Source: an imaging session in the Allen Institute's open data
# Inhibitory cells near the surface of visual cortex register how long ago a picture was last seen

A mouse watches eight photographs come and go for an hour. When one of them returns, a group of inhibitory neurons at the top of its primary visual cortex responds according to how long that picture has been away. If it left ten seconds ago, their activity tends to fall. If it left four minutes ago, with other pictures in between, their activity rises and stays up for about ten seconds. The same cells nearly double their signal when the pictures are first introduced. They are broadly tuned, typically responding to most or all of the pictures, and the mouse's choices show no sign of using what they register.

This account rests on one session in one mouse. Measurements are from that session; other work and guesses are marked as such.

## The circuit and the experiment

Cortical inhibition comes from several families of neurons. From other work, parvalbumin cells restrain the cell bodies of excitatory neurons, and somatostatin cells restrain their dendrites. VIP cells mainly inhibit somatostatin cells, and so can release excitatory neurons from inhibition. Layer 1, just under the surface, has its own inhibitory cells, which lie among axons arriving from distant parts of the brain.

In this adult female mouse, all these families could carry the calcium indicator jGCaMP8s, whose brightness rises with firing. The recording does not say which family a cell belongs to. It followed 395 cells in eight planes, about 11 times a second. I call the 204 cells at depths of 28–158 µm "upper" (layer 1 and upper layer 2/3) and the 191 at 194–316 µm "deeper".

The mouse was free to run on a disc. A photograph flashed for 0.25 s every 0.75 s, and the mouse earned water by licking when it changed to a different one. There were 224 changes, and 190 flashes were left out. Five minutes of grey screen came before and after the task, and a film ended the session. By the protocol, this was the stage at which a trained mouse meets a new set of pictures. The mouse licked after 81 of 85 changes in the first half hour, and after 20% of repeats. It then gradually quit, answering 2 of 52 changes in the last ten minutes.

Slow signals below are given relative to a cell's "grey level", its brightness just before the task. Brief responses are given relative to a baseline that follows the cell's slow changes in brightness.

## 1. New pictures set off a surge that fades fastest in the upper layers

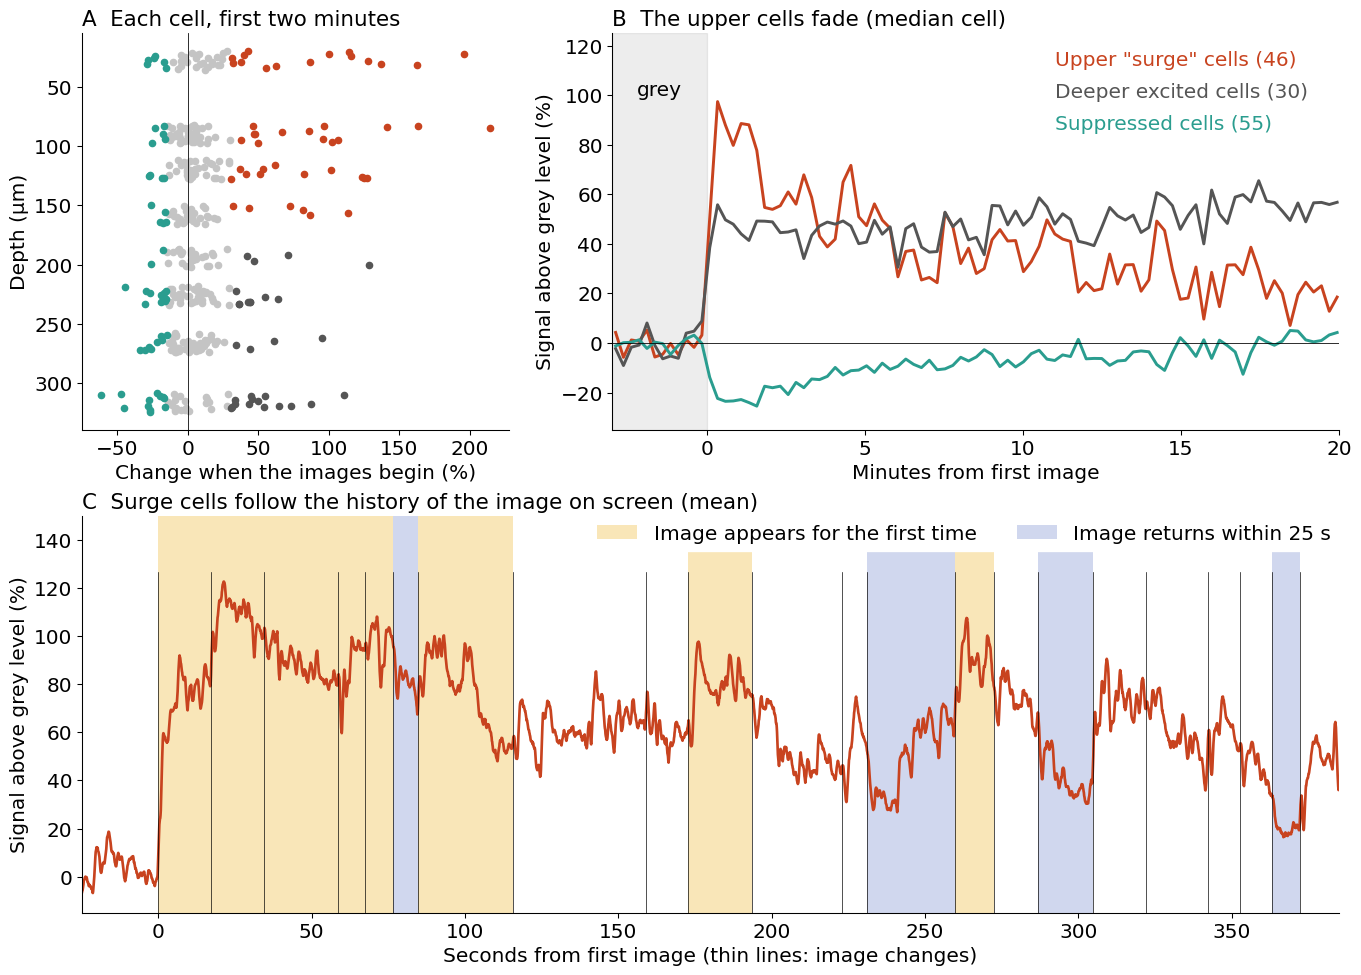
Most cells hardly changed their average activity when the pictures began: the median cell brightened by 4% over the first two minutes. But at the top of a continuous range, 76 cells rose by more than 30%, a step that no more than six cells took together later in the task. Another 55 fell by more than 15% (panel A).

Forty-six of the excited cells were upper cells, and I call them surge cells. Together they were 58% above grey level within two seconds, well before the first reward. The median surge cell stood 82% above grey level in the first two minutes, 40% at ten minutes and 23% at 15–20 minutes. Over that period the group faded with a time constant of about five minutes. The 30 deeper excited cells appeared to hold their level, going from 45% to 54%, and the suppressed cells to recover, from 22% below grey level to 3% below (panel B). The deeper group is the less certain: with a milder correction for the glow of surrounding tissue it shrinks to about ten cells, while the surge group keeps its size.

Running does not explain the surge. The mouse slowed from 26 to 19 cm/s when the task began, and both rise and fade were the same at matched speeds. The tissue around the surge cells gained less than a tenth as much light as they did.

The focus did drift, however, and deeper cells as a whole grew brighter. Measured against neighbours in the same plane, the surge cells went from 75% to 14%, the deeper excited cells faded a little, from 47% to 38%, and the suppressed cells recovered only partway, from 25% below to 14% below. By the end of the hour both excited groups had declined, to 15% (surge) and 24% (deeper) above the grey screen that followed.

No familiar set was shown for comparison, so the opening surge mixes novelty with the start of stimulation and of the task. But two pictures made their first appearance late, at 173 and 260 s, and they drove the surge cells back to 82% and 92% above grey level. The six returning pictures shown between two and five minutes reached 33–77% (panel C). Two events are thin evidence, but they suggest that the cells lose their drive picture by picture. The rest of the hour gives a much better test of that idea.

## 2. The cells register how long each picture has been away

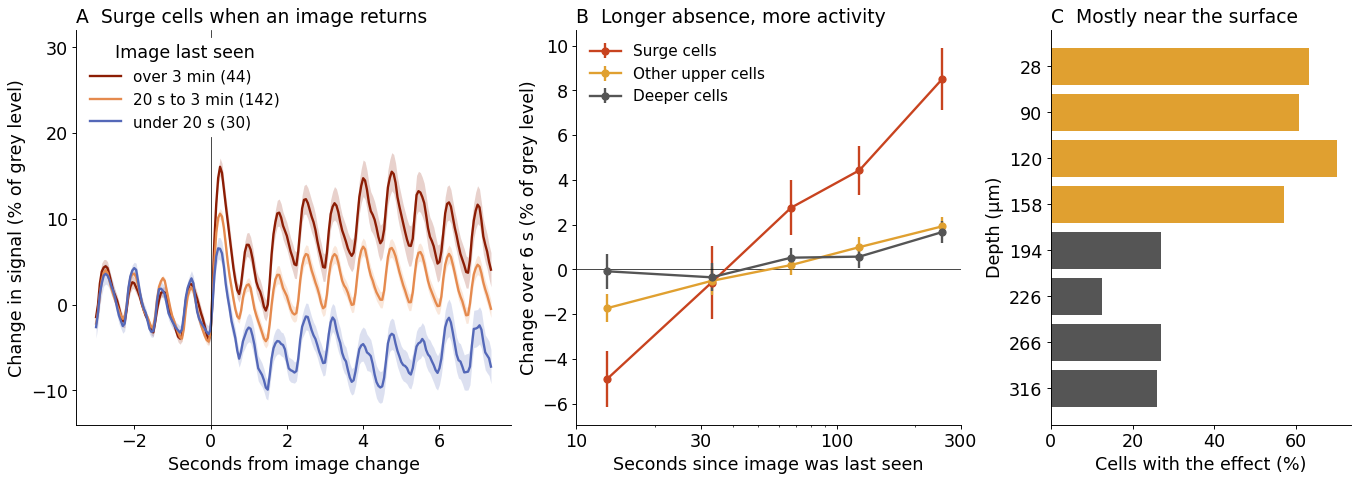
Pictures returned 216 times, after absences ranging from 8 seconds to nearly 9 minutes. When a picture came back within 20 s, surge cell activity over the next six seconds fell by 4.9% of grey level. When it had been away for more than three minutes, activity rose by 8.5% (panels A and B). Each doubling of the absence added about three percentage points. These values allow for time in the session, picture identity, preceding activity, running, licking and reward. The correlation with absence was 0.45, whereas pairing responses with the wrong trials never gave more than 0.21.

The difference was present within 0.3 s of the first flash, ahead of the typical lick at 0.51 s. It grew over the next five flashes and lasted about ten seconds. It had the same sign for all eight pictures, and it remained when the mouse missed the change. It was not merely a memory of the picture before last, since elapsed time still mattered after allowing for how many other pictures had intervened. Even among absences longer than a minute, longer ones gave somewhat more activity (correlation 0.21). The effect was strongest while the set was new, at 5.9 points per doubling in the first 20 minutes and 2.3 afterwards.

The signal was detectable in 38 of the 46 surge cells, in 63% of all upper cells, and in 23% of deeper cells (panel C). Deeper cells are harder to image, but the contrast remained among cells of similar signal quality, at 67% against 20%. Outside the surge group the signal was small, at 0.9 points per doubling in other upper cells and 0.6 in deeper cells.

Two results limit the reading. First, the total number of times a picture had been shown explained nothing further, although that total rose so closely with time in the session that its effect could be hidden. What these cells demonstrably carry is recency, and a lasting tally of familiarity is neither established nor excluded. Second, absence predicted neither the mouse's success, its reaction time, its licking nor its running. The task did not require such a memory, and for much of the hour the mouse answered nearly every change or almost none.

Fatigue of the surge cells themselves does not explain the effect. It was unchanged after allowing for each cell's own activity over the previous four minutes, and it held for the pictures that drove a cell least. The memory probably lies in something that tells pictures apart more sharply. My guess is that the cells pool many selective excitatory inputs, each of which weakens with use and recovers over tens of seconds to minutes. The sum would report how fresh the current picture is, whichever picture it is. Modelling shows that strengthening inhibition onto recently used excitatory cells can also produce novelty responses (Schulz and colleagues, eLife, 2021). Feedback from other areas, or a brief arousal triggered by a long-absent picture, could contribute too; no pupil measurement was available to test this.

## 3. Different cells fill the gaps, and they strengthen as the surge fades

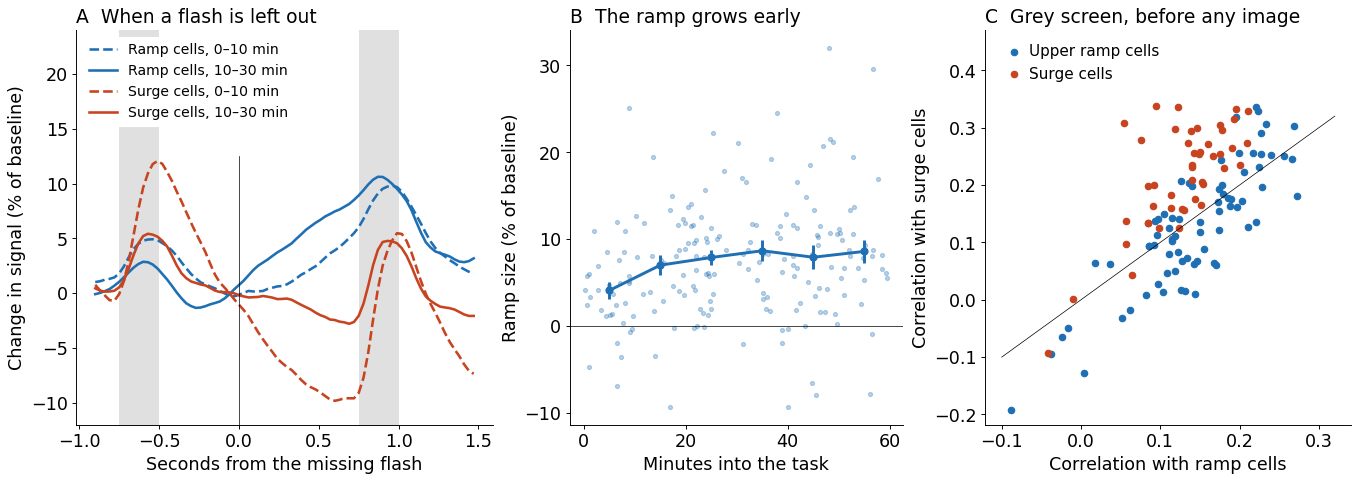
When a flash was left out, 116 cells (29%) climbed steadily until the next picture arrived (panel A). These ramp cells made up 40% of upper cells and 18% of deeper cells. They were largely separate from the surge cells. Only 7 of the 46 surge cells ramped, against 74 of the other 158 upper cells. By contrast, 33 of the 55 cells suppressed at the start of the task were ramp cells.

The ramp was present early but small. In cells identified from the second half hour, it measured 4.1% of baseline in the first ten minutes and 7.5% over the next twenty (p = 0.001). It then stayed near 8% (panel B). The growth came while the mouse was still performing well, and differences in running and licking did not account for it. Ramps also occurred when the mouse stood still. Although they grew as the surge faded, nothing here shows that surge cells hold ramp cells down.

After the first ten minutes, the climb began before the missing flash was due and ran smoothly through that moment. Continuous stimulation pushed these cells down: during the film, 106 of the 109 ramp cells outside the surge group were dimmer than on the preceding grey screen, by a median of 19%. The simplest mechanism is that visual input recruits inhibition onto these cells, and that they escape when the input pauses. No prediction of the missing picture is required. Electrical recordings from mixed cell types in this task likewise found ramps that continue uninterrupted through an omission, though those were steeper for novel pictures (Nitzan and Buzsáki, Science Advances, 2025).

Other work showed that VIP cells are driven by novel pictures, but with familiar pictures ramp between flashes and during omissions (Garrett and colleagues, eLife, 2020). That comparison was between sessions. Here the two patterns coexist in mostly different inhibitory cells, and the balance moves toward the familiar pattern within ten to twenty minutes.

## 4. The surge cells were a group before any picture appeared

On the opening grey screen, surge cells already fluctuated together. With the influence of running removed, their average pairwise correlation was 0.22. Random sets of upper cells matched for depth or signal quality gave 0.12–0.13, and none of a thousand sets of either kind reached the surge cells' value.

These spontaneous partnerships anticipated a cell's later role (panel C above). Given one surge cell and one upper ramp cell, their correlations on the grey screen picked out the surge cell 89% of the time. Signals from the surrounding tissue managed 52%, which is chance. The surge cells were scattered across the field, an average of 184 µm apart against 178 µm for random cells, so they were not one local patch.

Their spontaneous activity came in slow swells, 14 in just under five minutes. A typical swell lasted 2.6 s, involved about 45% of the group and peaked 20% above grey level. The largest reached 34%, compared with 123% at the height of the response to new pictures. The swells were not theirs alone. Other upper cells swelled about as often and largely in step (correlation 0.74 between the group averages), but rose only about 6% at those moments. Single surge cells were slow too: their fluctuations persisted for about 3.0 s, against 2 s in other upper cells and 1.3 s in deeper cells, though calcium handling as well as firing may set that figure.

The groups are not sharply opposed. Surge and ramp cells were positively correlated with each other (0.13), and the ramp cells were scarcely more cohesive (0.14). About half of the upper ramp cells also carried a weak recency signal. Still, new pictures evidently recruited an existing group, probably held together by shared input or common cell type. In other work, inhibitory cells of the same molecular type have more strongly correlated spontaneous activity (Bugeon and colleagues, Nature, 2022).

## 5. The fast response is dense, and outlasts the mouse's interest

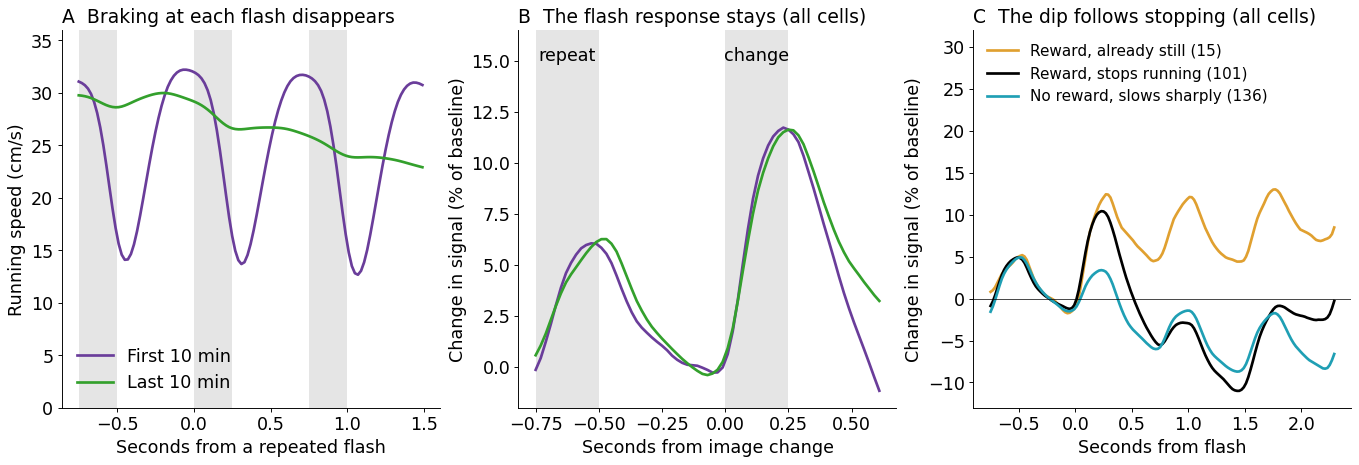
Beneath these slow signals ran a fast response that was anything but sparse. It began within about 50 ms of each flash, and 370 of the 395 cells (94%) showed it. Even with all the surrounding tissue's signal subtracted, 316 did. Fifty-seven percent of cells responded to all eight pictures, or about a quarter after that stricter subtraction. On a scale from 0 for equal responses to 1 for a single effective picture, median selectivity was 0.12. Preferences were real nonetheless. A typical cell's best picture evoked about three times the response of its worst, and a surge cell's about four times. The population identified the picture on 73% of held-out flashes, and the surge cells alone on 35%, where chance is about one in eight.

A changed picture evoked nearly twice the response of a repeated one, 9.7% against 5.1% of baseline. This boost was spent in a single flash. After changes that the mouse ignored, the second flash already gave 5.0%. The circuit therefore shows history on at least two scales, a widespread boost lasting one flash and a mostly superficial signal reaching back minutes.

The fast response hardly depended on whether the mouse was working. Early on, the mouse braked at every flash, from about 31 to 13 cm/s, as if preparing to lick. In the last ten minutes it often stood still, and when it did run that swing was only 3 cm/s (panel A). Its success had fallen from 91% to 4%. Yet the response to a change was 10.4% in the first ten minutes and 10.2% in the last (panel B). One result points the other way. During the transition, detected changes evoked more than missed ones (10.8% against 7.9%), but the difference was marginal after allowing for running, picture and time.

The likely source of this response is pooled input from nearby excitatory cells, which would make inhibition broad and proportional to visual drive. Whatever made the mouse quit, this part of cortex had not stopped registering changes.

## 6. The dip after a reward belongs to stopping

About 1.3 s after most rewarded changes, the population fell 9.1% below its preceding level, which looks like suppression by reward. But those were the 101 occasions on which the mouse stopped running to drink. Sharp slowdowns without a change, lick or reward produced a similar fall of 7.2%. On the 15 rewarded changes when the mouse was already still, activity instead rose by 5.8% (panel C). The 41 missed changes that it ran straight through produced no dip either.

Running was a strong influence generally. Late in the task, 84% of cells were more active during running. On the closing grey screen only 42% were, and 16% were less active. There the ramp cells still followed running (median correlation 0.21), but the surge cells did not (−0.10). Other work also finds that the effect of running on inhibitory cells depends on visual context (Pakan and colleagues, eLife, 2016). The dip is probably the withdrawal of drive that accompanies locomotion, although movement of the brain during braking cannot be fully excluded.

## What the circuit seems to do

In this mouse, nearly every inhibitory cell responded to the flashes, and most followed movement during the task. The upper layers added something slower. One pre-existing group signalled that the current picture was new or long absent. Another was most active when pictures paused, and gained strength as the set lost its novelty.

The effect on the cortex depends on who the surge cells are. If they are VIP cells, as their response to new pictures suggests, they would lift inhibition from excitatory dendrites for several seconds whenever a picture is fresh. Their failure to follow running on the grey screen fits that identity poorly, however, and 15 of the 46 lay in the shallowest plane, in layer 1. In other work, layer 1 cells marked by NDNF deliver prolonged inhibition to those same dendrites (Abs and colleagues, Neuron, 2018). The group may contain both kinds, or others. Identifying these cells molecularly would suggest whether a fresh picture opens the dendrites to distant input or closes them.

